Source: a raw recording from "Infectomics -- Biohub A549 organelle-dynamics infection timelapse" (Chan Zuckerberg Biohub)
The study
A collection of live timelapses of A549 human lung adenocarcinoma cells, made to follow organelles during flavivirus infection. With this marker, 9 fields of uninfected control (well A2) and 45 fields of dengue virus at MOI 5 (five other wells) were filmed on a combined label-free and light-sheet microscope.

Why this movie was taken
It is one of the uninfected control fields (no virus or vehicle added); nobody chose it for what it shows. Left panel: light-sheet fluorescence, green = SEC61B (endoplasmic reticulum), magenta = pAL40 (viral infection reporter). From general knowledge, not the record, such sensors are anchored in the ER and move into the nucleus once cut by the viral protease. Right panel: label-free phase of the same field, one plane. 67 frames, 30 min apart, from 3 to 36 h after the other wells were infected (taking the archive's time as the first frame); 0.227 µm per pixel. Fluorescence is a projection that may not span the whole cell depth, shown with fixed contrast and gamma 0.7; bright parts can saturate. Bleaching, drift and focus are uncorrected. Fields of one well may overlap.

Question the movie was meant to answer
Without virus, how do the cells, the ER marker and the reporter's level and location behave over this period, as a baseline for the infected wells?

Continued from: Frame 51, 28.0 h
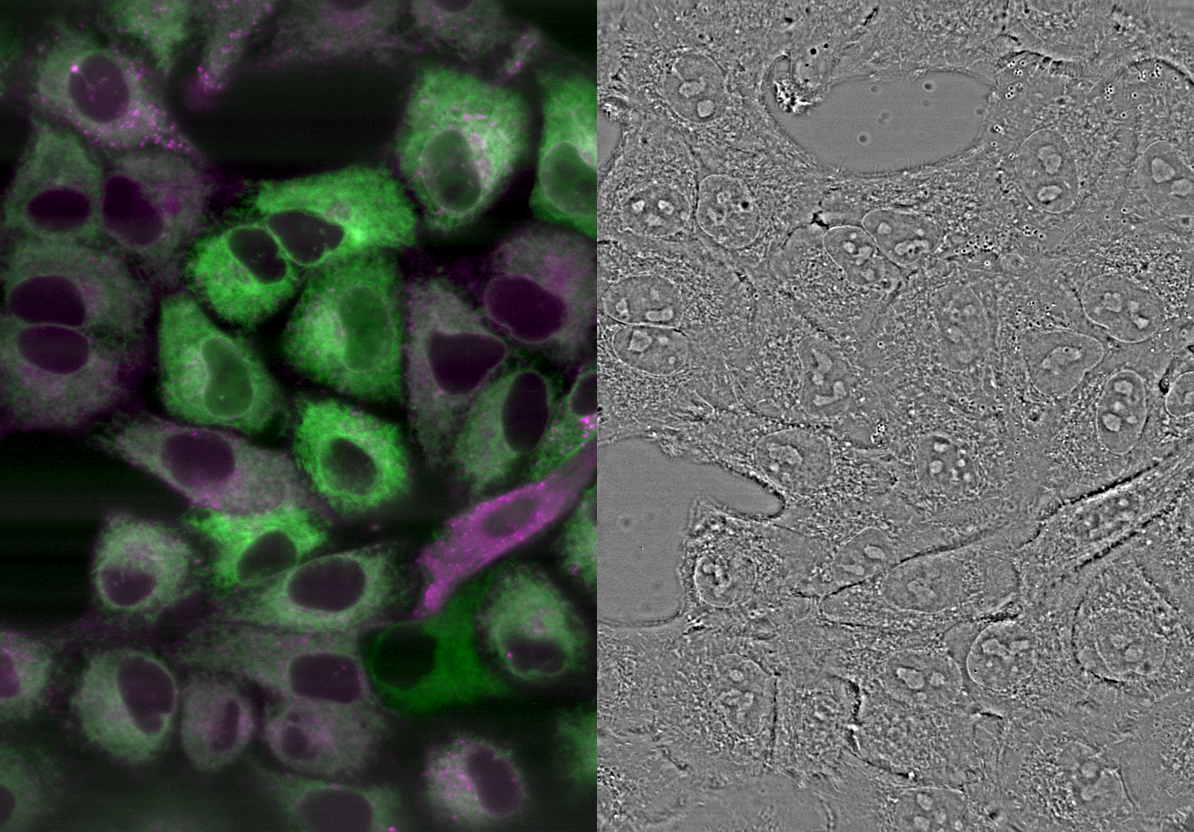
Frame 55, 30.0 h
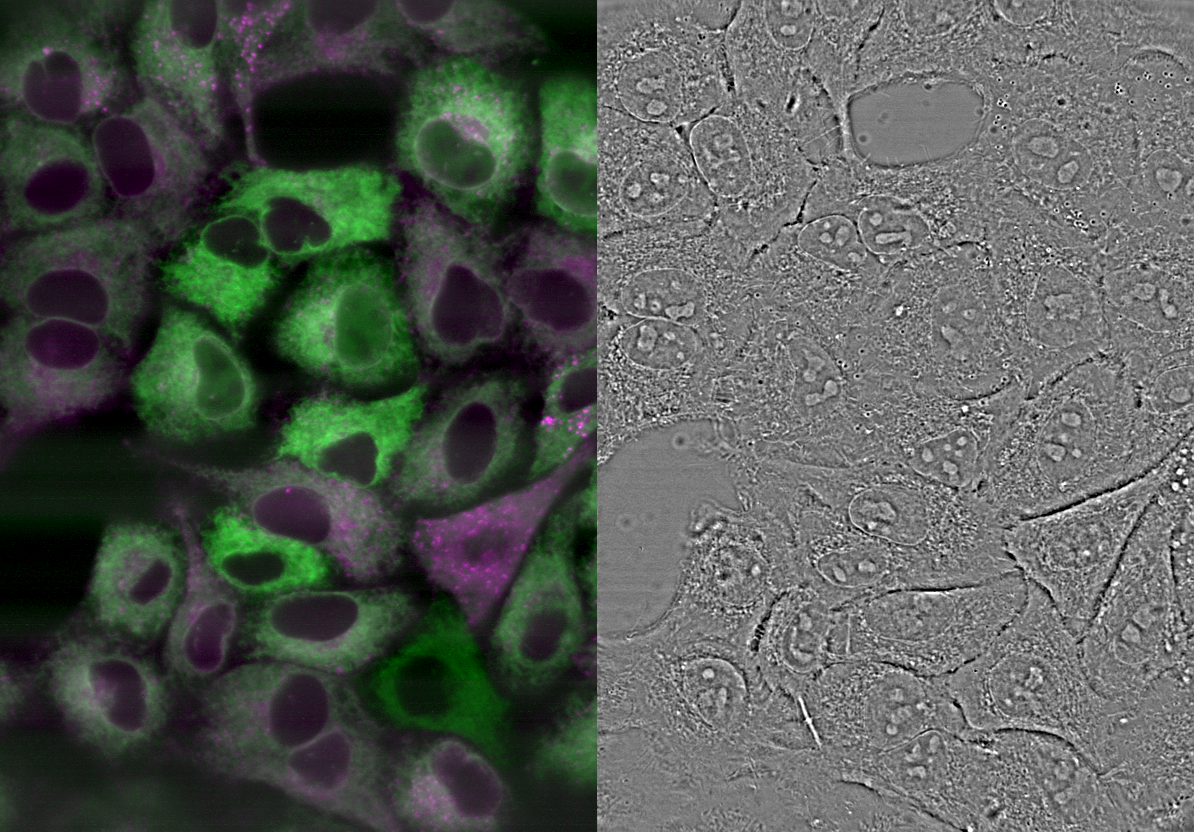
The uninfected layer mostly rearranges and closes gaps here; I see no complete new mitosis, though a cell cut by the right edge is round at 29.0 h and may be dividing outside view. The cell bordering the left-hand gap pushes between two SEC61B-bright neighbours, its nucleus advancing about a nuclear length while a thin tail trails toward the gap. The bright neighbour above withdraws its lower margin and spreads upward, leaving its nucleus eccentric and notched, probably because the passing cell or its own contractile cytoskeleton deforms it.

The lower-centre daughters separate after 28.0 h: one elongates between neighbours and extends a long process upward, while the other settles beside an adjacent cell. Both nuclei enlarge. SEC61B over them falls from about half to a fifth of the cytoplasmic level, but pAL40 stays above half, so flattening clears the overlap faster than the reporter haze. A pAL40-punctate cell advances across the upper gap, shrinking it.

The very pAL40-rich cell broadens into a triangle, and its puncta disperse; its nucleus stays at about half the cytoplasmic level or less. The migrating cell's nuclear pAL40 rises from about 0.4 to 0.8 of cytoplasm by 29.0 h, then eases, while SEC61B there stays below 0.2. Overlap cannot easily explain that, so a brief nuclear reporter pool is likelier. The reporter-poor cell spreads again.

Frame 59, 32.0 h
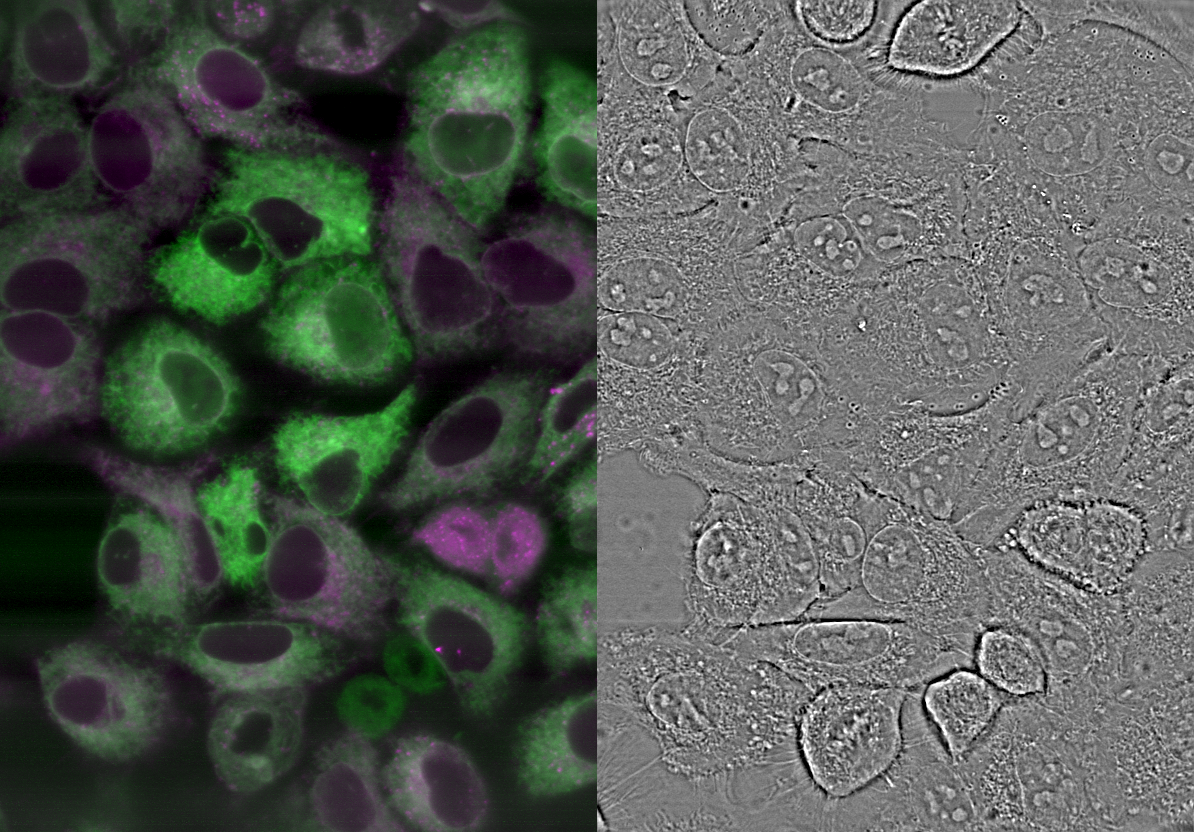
Division resumes as a cluster, so the late culture remains proliferative. The very pAL40-rich cell is flat at 30.5 h, round on the substrate at 31.0 h, two daughters at 31.5 h and already spreading with hazy new nuclei at 32.0 h. High reporter expression therefore does not block mitosis. The reporter-poor cell narrows onto long processes, rounds with ER around an irregular dark centre at 31.5 h, and splits by 32.0 h, about 23.5 h after its mother, a plausible A549 cycle time. Its daughters again lack pAL40.

The lower-centre cell beside them and two upper cells are now rounded, with condensed chromosomes visible in phase in the clearest of them.

The bright SEC61B cell squeezed between two neighbours shows two dark compartments, but phase shows one oval nucleus, favouring an envelope fold or overlying ER. Bright pAL40 puncta again lie over the right-hand neighbour's otherwise dark nucleus, where they have come and gone since about 25–26 h; discrete spots suggest vesicles or aggregates rather than released reporter.

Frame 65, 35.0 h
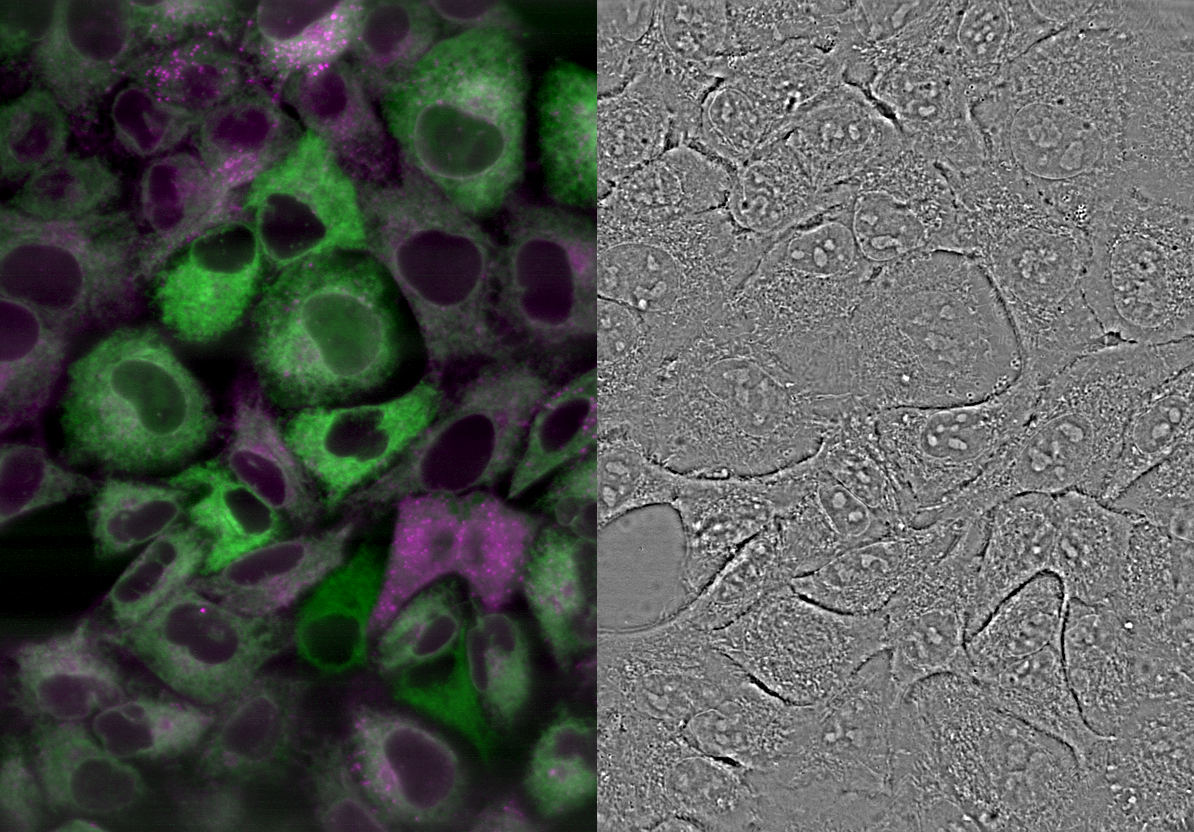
The uninfected layer goes through its densest burst of division so far, because cells born in the first wave come due together. The lower-centre cell divides by 32.5 h, along with cells at the upper edge. Then at least six more divide: the lower-left cell by 33.5 h, two adjacent upper-left cells, the right-hand neighbour and the central cell by 34.0 h, and the left gap-edge cell by 34.5 h. The lower-centre, lower-left, central and gap-edge cells all trace back to the three divisions at 6.5 h, giving cycles of 26–28 h; the right-hand neighbour, born at 11.5 h, took 22.5 h. The central cell's nucleus is about 15 µm wide at 33.0 h. At 33.5 h the cell has contracted, phase shows no nuclear outline, and only a narrow ER-free gap remains, probably chromosomes and spindle; half an hour later it is a round pair. Its daughters reattach on either side of a SEC61B-bright cell. The reporter-poor daughters separate and spread, still without visible pAL40.

The squeezed bright cell's two compartments become one oval nucleus, supporting the fold reading. Another bright cell develops a deep envelope notch without dividing.

pAL40 puncta pass into daughters, and the very rich pair flattens with nuclei dimmer than cytoplasm. The right-hand neighbour divided despite its nuclear puncta, and I see no sustained nuclear accumulation.

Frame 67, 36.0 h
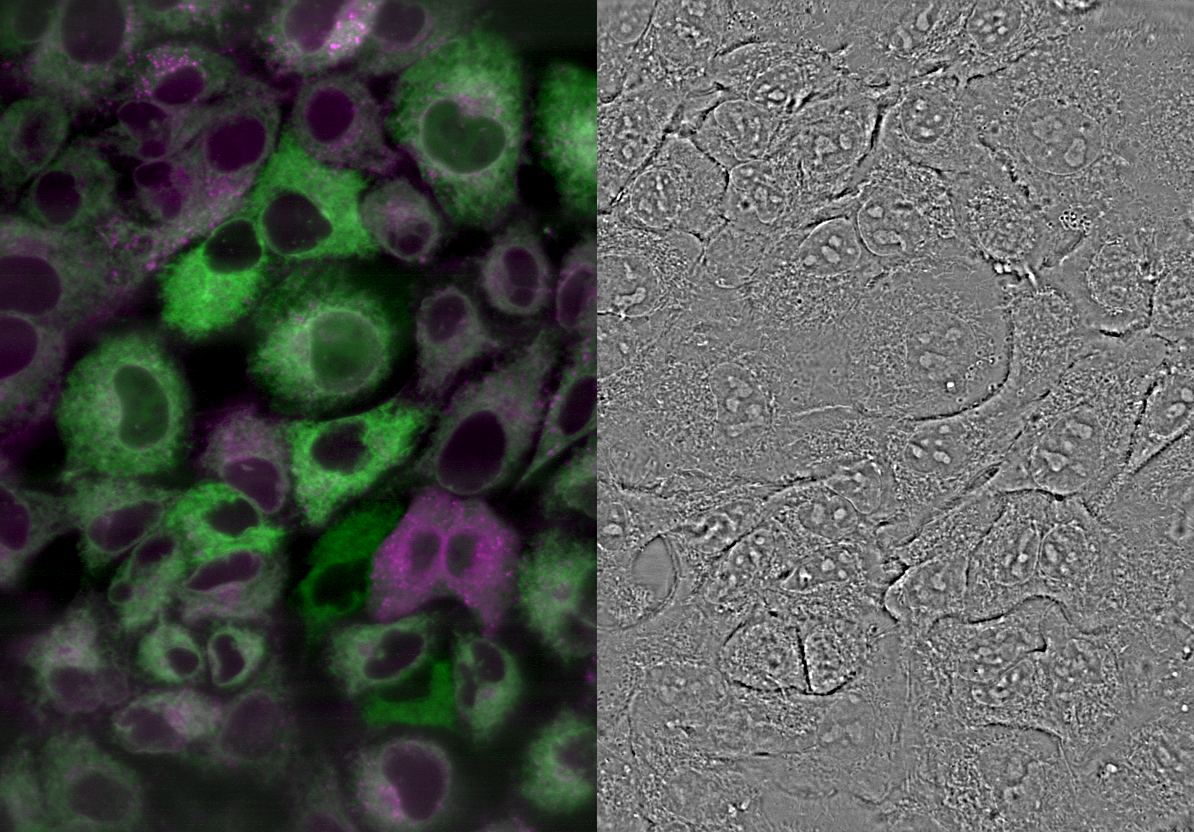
The division burst continues to the end of the movie, with three more cells dividing within this hour. All three are flat with outlined nuclei at 35.0 h. By 35.5 h the lower-left cell is already in anaphase or early telophase, with two chromosome masses visible in phase and SEC61B around a paired dark centre; one right-hand cell has a metaphase-like plate and its neighbour has contracted into a curved shape, with retraction fibres between them. By 36.0 h each is a pair with small, re-outlined nuclei, so division can fit within about an hour. The two right-hand cells are sisters, the daughters of the formerly bilobed-nucleus cell, so they divide in step about 26.5 h after their own birth.

The upper-right SEC61B-bright cell's nucleus gains a deep notch without dividing, and the left-hand gap almost closes. In the very pAL40-rich daughters, nuclei become clearer and darker, near 0.4 of the cytoplasm, so there is no sustained release.

As a baseline, uninfected cells keep proliferating and reshape ER and nuclei largely reversibly. pAL40 varies widely in level and shows no sustained nuclear accumulation. A faint nuclear reporter signal, rising briefly in some interphase cells and after mitosis, is the background for judging infection.

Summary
SEC61B marks a continuous ER and nuclear envelope, while intact pAL40 should stay on ER membranes until viral protease cuts it; a published sensor of this kind carries a nuclear localization signal (PMC9640912). Without virus, A549 cells kept growing, and a sparse island at 3 h became a nearly continuous layer by 36 h. Divisions were frequent from 3.5 to 18 h, sparse from about 19 to 30 h (one clear at 27–28 h), and dense again from 31 to 36 h. Dividing cells typically rounded on retraction fibres, with ER around the chromosome region. Daughters then had ER-bordered nuclei, often within an hour of the mother still being flat, and spread. Ten cells followed from birth to division took 21.5–28 h, including the pAL40-poor cell (23.5 h); longer cycles would run past the end. Between divisions, cells migrated and closed gaps; most folded, lobed or notched nuclei later smoothed, probably as mechanical stress eased. I saw no clear death of a tracked cell.

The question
For this field the movie answers location well and level partly. pAL40 stayed mainly cytoplasmic, with no sustained rise above cytoplasm in any nucleus I followed, including the very pAL40-rich cells (mostly 0.35–0.5 of cytoplasm). Ordinary interphase nuclei carried pAL40 at roughly 0.3–0.6 of cytoplasm, while SEC61B there was mostly below 0.25, so overlying ER is not the whole cause. Two nuclei rose briefly to about 0.8 and fell back (16.5–21.5 h; 29–30.5 h). In one dengue-infected field, nuclei with clear reporter signal reached about 3.5–9 times the cytoplasm at 15–25 h, far beyond this background. Level fell: bright pAL40 puncta per cell area dropped by about two-thirds or more, and mean SEC61B by about half, between 3 and 36 h here and in two other uninfected fields of the well. Bleaching, flattening, dilution and real loss are not separable. The ER stayed continuous between divisions. One well cannot show variation between wells.

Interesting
First, nuclear SEC61B haze follows families. Two bright cells at 3 h have it, mostly at 0.3–0.6 of cytoplasm, as do their descendants to 36 h, whereas another bright lineage stays mostly below 0.2. Their pAL40 haze is usually no stronger than their SEC61B haze, so overlying cytoplasm is unlikely to explain the difference; free tag or inner-membrane SEC61B is possible. I am confident of the pattern, unsure of the cause. Confocal sections and blotting for free tag would test it.

Second, pAL40 shows the opposite mismatch in ordinary cells: a nuclear signal with little SEC61B. Some uncut, degraded or leaked reporter may reach the nucleus without protease, which would limit detection of early infection. Wider blur in the reporter channel is the main alternative. A cleavage-dead reporter, imaged confocally, would test it.

Third, the two waves are about one cycle apart because many late divisions are by daughters of the first wave. Sisters divided from 0 to 4.5 h apart, so synchrony is partial. pAL40 level is inherited too: the poor cell stays poor through two divisions, and low or silenced expression would make such cells poor infection sensors. Measuring transgene copies and transcripts in sorted low cells, then infecting them with viral-antigen staining, would test it.

